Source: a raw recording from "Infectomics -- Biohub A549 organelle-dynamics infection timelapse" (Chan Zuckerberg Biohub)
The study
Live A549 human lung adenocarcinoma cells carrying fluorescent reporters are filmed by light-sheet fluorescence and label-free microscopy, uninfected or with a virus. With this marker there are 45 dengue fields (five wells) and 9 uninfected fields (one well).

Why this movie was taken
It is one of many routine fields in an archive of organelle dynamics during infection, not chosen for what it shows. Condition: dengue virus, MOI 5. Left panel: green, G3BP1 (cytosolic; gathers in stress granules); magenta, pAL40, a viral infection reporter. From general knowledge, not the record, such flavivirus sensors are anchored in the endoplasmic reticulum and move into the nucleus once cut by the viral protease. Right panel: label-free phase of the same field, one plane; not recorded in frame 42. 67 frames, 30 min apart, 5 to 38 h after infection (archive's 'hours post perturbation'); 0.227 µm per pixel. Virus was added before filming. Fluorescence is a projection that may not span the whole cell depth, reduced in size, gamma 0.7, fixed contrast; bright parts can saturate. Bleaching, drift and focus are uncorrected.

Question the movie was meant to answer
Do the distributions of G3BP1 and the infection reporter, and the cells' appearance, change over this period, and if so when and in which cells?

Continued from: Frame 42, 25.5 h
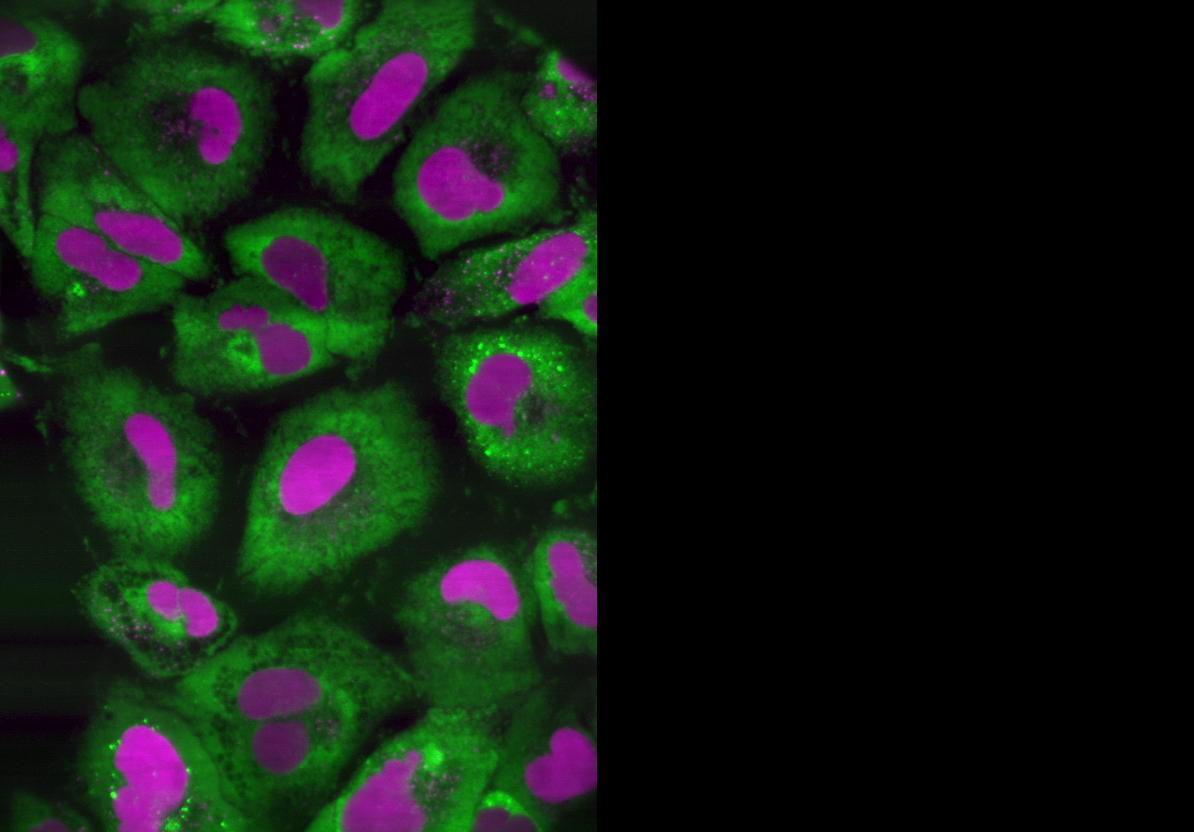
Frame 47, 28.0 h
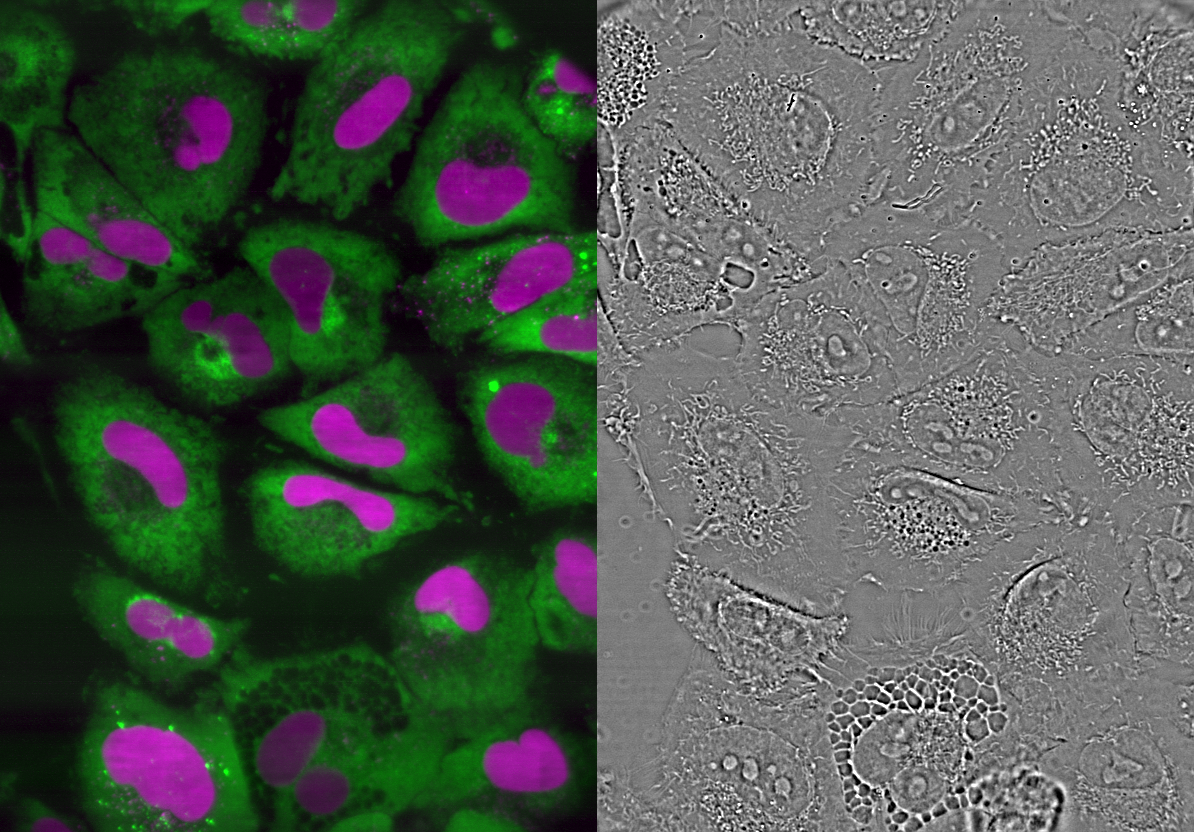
One strongly reporter-positive cell divides while another dies, so high nuclear reporter does not dictate a single fate. The large central cell rounds by 26.0 h, spilling its reporter throughout the cell, and becomes two spiky, respreading daughters by 26.5 h. Their nuclei have regained most of the reporter by 27.0 h. This release and rapid reimport shows that much of it is soluble and import-competent, as expected of a cleaved sensor, though it does not prove viral cleavage.

The broad lower-edge cell, intact at 26.0 h, collapses into a blebbed body by 26.5 h and largely loses its fluorescence by 27.0 h, probably through apoptosis followed by membrane rupture.

The binucleate cell's vesicles swell into tightly packed, G3BP1-excluding compartments, and a G3BP1 crescent returns beside its nuclei by 26.0 h. The small puncta-rich cell carries a similar patch, and its vacuoles largely vanish by 27.5 to 28.0 h, so vacuolation is reversible. By 28.0 h new vacuoles are forming in an upper-left cell and in one at the top-left edge, so the change is spreading. Fluid-filled ER or endosomal vacuoles now seem likelier than mitochondria or lipid droplets. The rounded cell at right loses most granules but keeps one large G3BP1 condensate.

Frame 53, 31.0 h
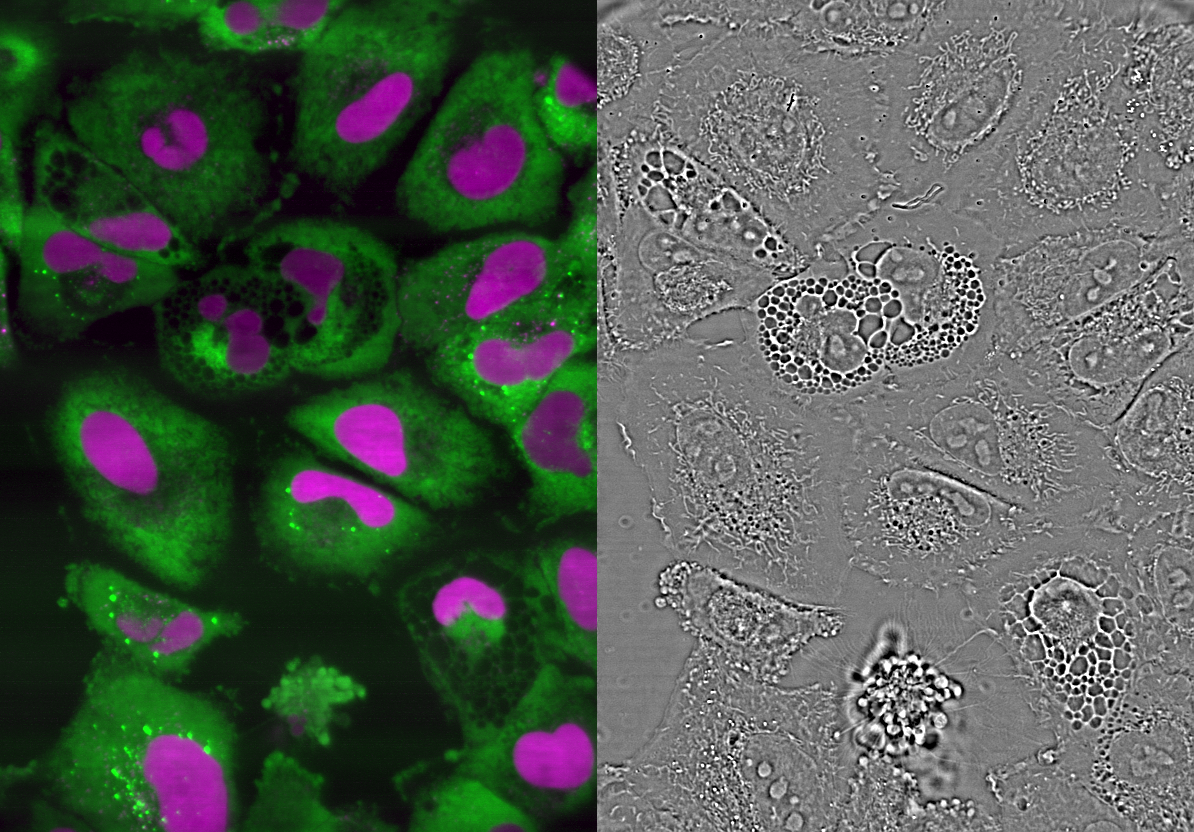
Massive vacuolation is spreading, and one vacuolated cell has now died. The binucleate cell's compartments become fewer and larger by 30.0 h, probably through fusion, then the cell collapses between 30.5 and 31.0 h into a blebbed remnant with little reporter.

The upper-left cell has filled with vacuoles by 28.5 h. The strongly reporter-positive cell at lower right begins at 29.0 h. So does one of the two sisters born in the 17.0 h division; the other follows by 30.0 h, so these sisters respond about an hour apart. ER swelling is plausible: Zika virus causes ER-derived vacuoles and a paraptosis-like death [PMC6971992]. Macropinocytic vacuoles remain possible without a membrane marker.

These two sisters and the lower-right cell had juxtanuclear G3BP1 patches beforehand, as did the binucleate cell, so such patches may mark early membrane reorganisation.

Discrete granules also form without vacuoles. The small puncta-rich cell, already cleared of its vacuoles, turns its patch into discrete granules from 29.0 h. One daughter of the large central cell is smooth at 29.5 h, fills with foci by 30.0 h and has fewer by 31.0 h, while its equally reporter-rich sister stays smooth.

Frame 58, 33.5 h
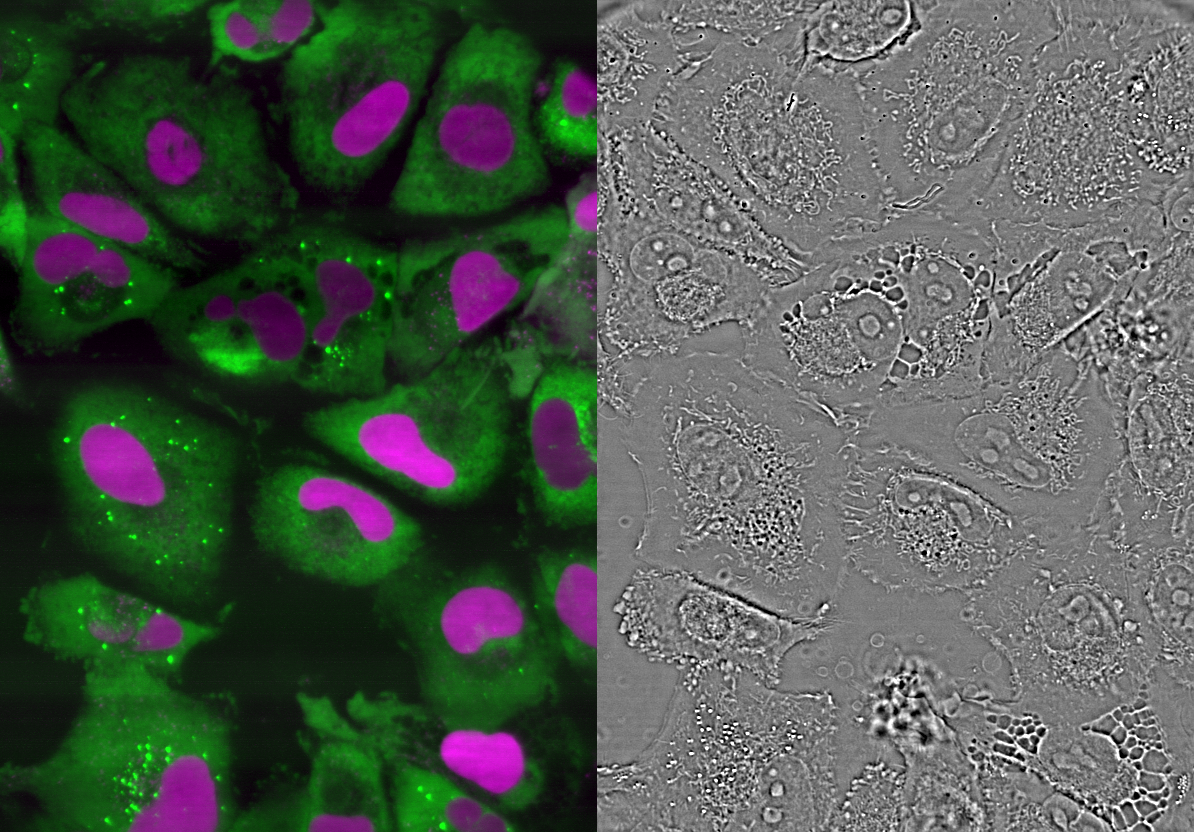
Massive vacuolation reverses in several cells, so it need not lead to death. In the strongly reporter-positive cell at lower right, tightly packed compartments become fewer and larger by 32.0 h, then vanish by 33.0 h as cytoplasm and threadlike organelles return and the nucleus fills out. Fusion followed by emptying or resorption is likely. The upper-left cell also clears by 33.0 h, and the central sister pair regresses partially. This weakens a paraptosis-like reading, though not ER swelling itself. New vacuoles still enlarge in the bottom-right cell. As the pair's vacuoles shrink, G3BP1 granules appear in it from 32.0 h beside a persistent bright juxtanuclear patch.

Death can also occur without massive vacuolation: a granule-bearing cell at right collapses into a blebbed remnant between 31.0 and 31.5 h, probably by apoptosis. The earlier binucleate remnant balloons by 32.0 h and loses its G3BP1, suggesting membrane rupture.

The large, reporter-rich cell left of centre forms fine G3BP1 granules by 33.0 h, which coarsen by 33.5 h. This is its second episode, nine hours after its first dissolved at 24.0 h, so one cell can enter and leave this state repeatedly. A nearby daughter of the large central cell has lost its foci.

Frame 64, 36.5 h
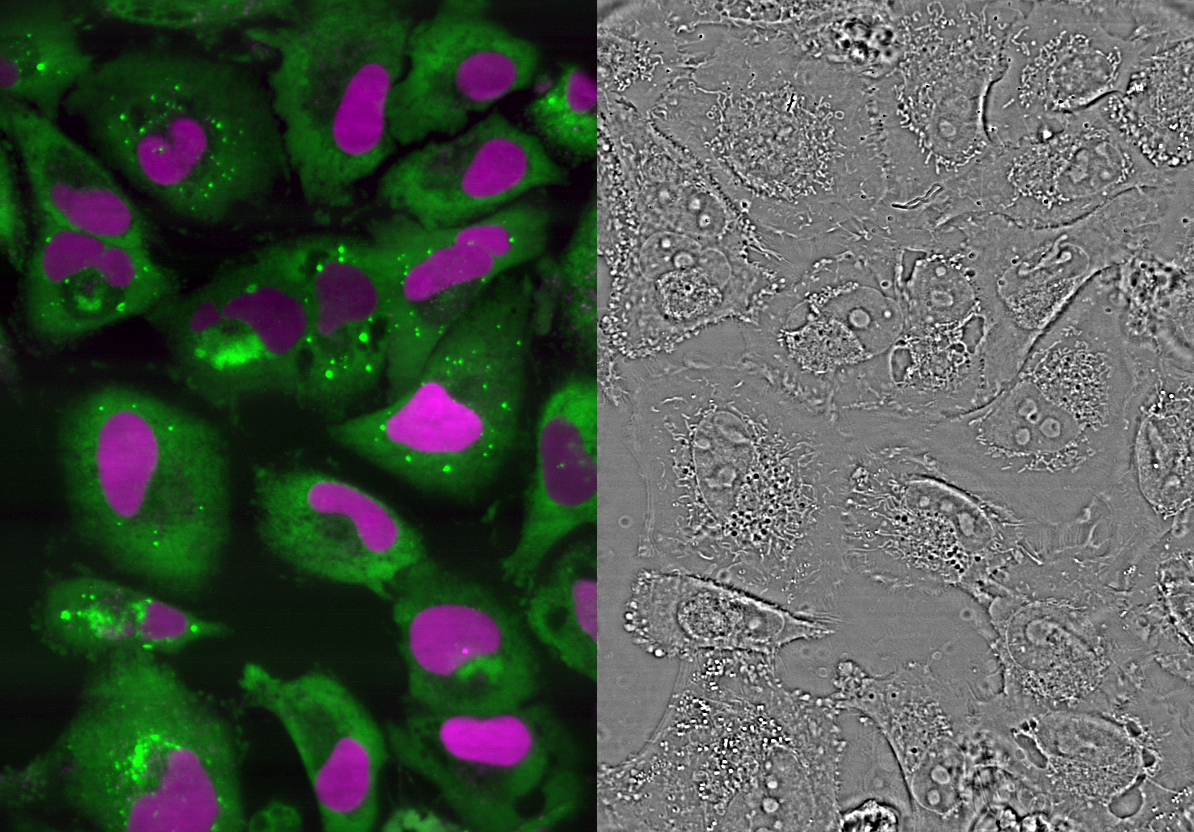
Infected cells keep entering and leaving translation arrest independently. The strongly reporter-positive cell right of centre, the daughter that stayed smooth when its sister formed foci at 30.0 h, fills with fine granules by 36.0 h and has fewer, larger ones by 36.5 h, when its upper neighbour also forms foci; the sisters thus respond about six hours apart. The broad upper-left cell forms foci by 34.5 h and keeps many at 36.5 h. The large cell left of centre loses most of its granules, while the central sister pair keeps large ones beside its bright juxtanuclear patch.

In the spindle-shaped cell, which is the small puncta-rich cell that cleared its vacuoles by 28.0 h, granules cluster into a dense G3BP1 patch from about 34.5 h. At the lower-left edge granules beside the nucleus become embedded in a similar patch by 36.0 to 36.5 h. Patches and stress granules are therefore not cleanly separate.

Division continues: the reporter-positive upper-right cell is round by 34.0 h, shows a metaphase-like bar at 34.5 h, and has two daughters with reporter-filled nuclei by 35.0 h. Meanwhile the top-edge cell loses its reporter and fragments, and a granule-bearing cell at the bottom edge probably dies.

Vacuoles also regress in the central pair and the bottom-right cell, strengthening the case for reversibility.

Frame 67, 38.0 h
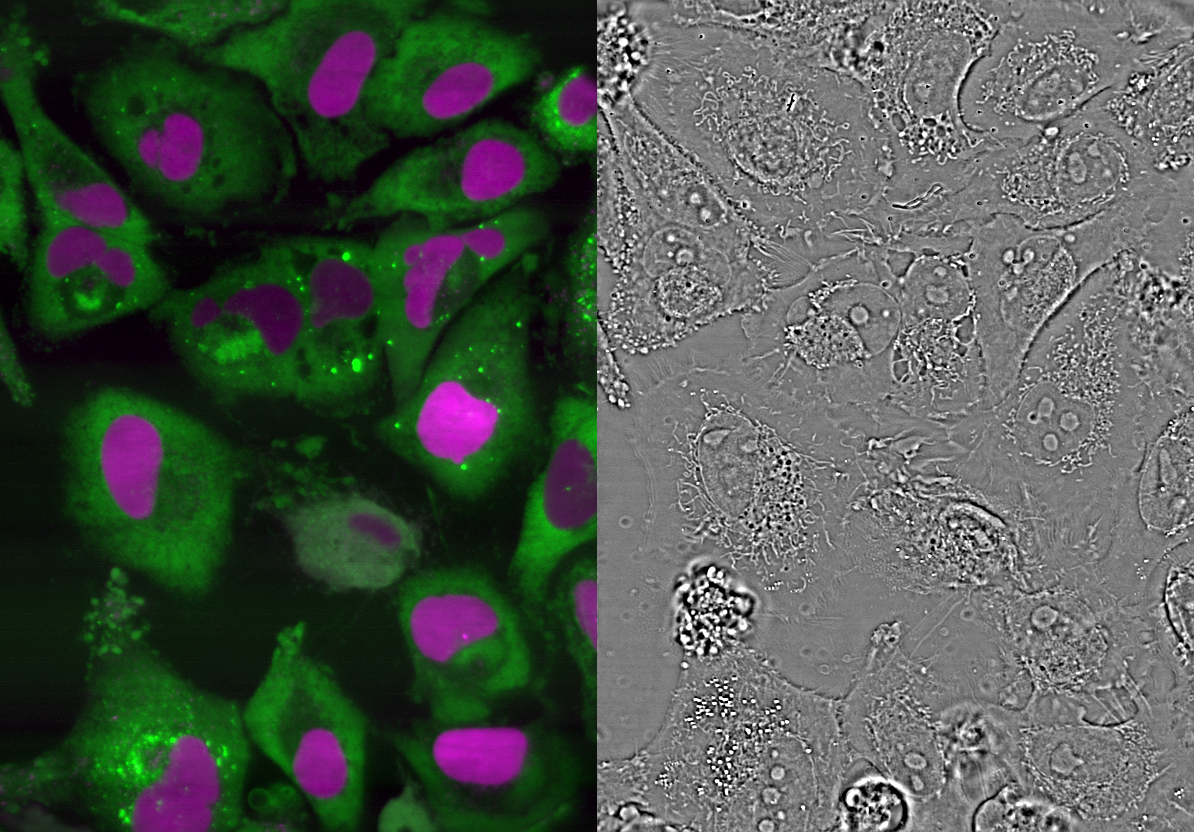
Death now accelerates and takes two forms. The spindle-shaped cell, with its dense G3BP1 patch and granules, is intact at 37.0 h but a cluster of blebs by 37.5 h, its reporter reduced to a small body and then lost, probably by apoptosis. It had cleared its vacuoles about ten hours earlier, so recovery from vacuolation does not ensure survival. The granule-bearing cell at the top-left edge collapses similarly by 38.0 h. The cell below the strongly reporter-positive one, its sister, dies differently, without massive vacuoles or vigorous blebbing and hours after its granules had dissolved. From 37.5 h its reporter spreads into the cytoplasm, its nucleus shrinks and G3BP1 fades, suggesting nuclear-barrier failure and then leakage through the plasma membrane, as in lytic death. Unlike the mitotic release seen at 26 h, the cell does not round up and the nucleus does not refill.

Stress granules do not commit cells to die: they largely dissolve in the upper-left cell and diminish in the strongly reporter-positive one. The lower-left cell also survives as its dense patch loosens into scattered foci. Uninfected fields filmed to the same time show dim nuclei, smooth G3BP1 and no massive vacuolation, so these responses go with infection, although they come from a single well.

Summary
Dengue translates its polyprotein at the ER, where its protease should also cut pAL40 and free the reporter to enter nuclei. G3BP1 independently reports stalled translation by condensing into stress granules. At 5 to 8 h these A549 cells looked normal: they migrated and divided, G3BP1 was diffuse, and reporter was mainly juxtanuclear or punctate. Nuclear reporter rose first in one upper-right cell, doubling between 7.0 and 9.5 h, then in several cells from 11 to 13 h, and filled most nuclei by 19.5 h, reflecting uneven onset of protease activity. Granules appeared in that first cell at 14 h, in a second at 16 h, a third by 19.5 h, and in many from 22 h as unsynchronised episodes that often coarsened and dissolved; at least two cells had two episodes. Juxtanuclear G3BP1 patches appeared from 19 h. Massive vacuolation began around 25 h and reversed in several cells. Deaths began at 26.5 h and became more frequent by 38 h, mostly by blebbing collapse, with one apparent lytic death. Some reporter-positive cells still divided, as late as 35 h.

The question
Largely answered. All three readouts change. Reporter moves into one nucleus by 9.5 h, more at 11 to 13 h and most by 19.5 h (compare 5, 9.5, 13 and 19.5 h). G3BP1 condenses in only a subset at any one time: the upper-right edge cell at 14 h, the broad lower-edge cell at 16 to 16.5 h, the upper-right puncta-rich and binucleate cells at 19.5 h, the rounded right-hand cell at 25 to 25.5 h, and several cells at 38 h. Vacuolation and death follow from 25 and 26.5 h. Reporter level did not predict which cells formed granules or died. Three uninfected fields from one well showed no lasting nuclear filling, granule episodes or massive vacuolation when sampled over the same hours, while a second dengue well showed all of them, so the changes go with infection. This movie alone cannot show that viral cleavage or PKR causes them; it has no viral stain or uncleavable sensor.

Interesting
1. Stress granules form, coarsen and dissolve cell by cell, return in the same cell (left of centre at 22.5 and 33 h), and differ between sisters (30 versus 36 h). Hepatitis C virus drives such oscillation through eIF2α phosphorylation opposed by GADD34 [reviewed in PMC4996823]; PKR could do the same here. I am confident of the reversibility, less of the cause. Imaging a translation reporter every few minutes, with PKR or GADD34 knockout, would test it.

2. Juxtanuclear G3BP1 patches preceded vacuolation in four cells, but granules merged into patches at 34.5 to 36 h. They could be clustered granules or G3BP1 at remodelled membranes; confidence is low. Staining for double-stranded RNA, NS3, ER and centrosome, plus cycloheximide, which dissolves stress granules, would separate these.

3. Massive vacuoles cleared in several cells by 33 h. The binucleate cell died while vacuolated, and the small puncta-rich cell died at 37.5 h, ten hours after clearing; the others in view survived to 38 h. This suggests recoverable ER or endosomal swelling rather than immediately committed death. Clearance is well supported, vacuole identity is not. Live ER and endosome markers, dextran uptake and macropinocytosis inhibitors would identify their origin, and tracking many cells would show whether they predict later death.

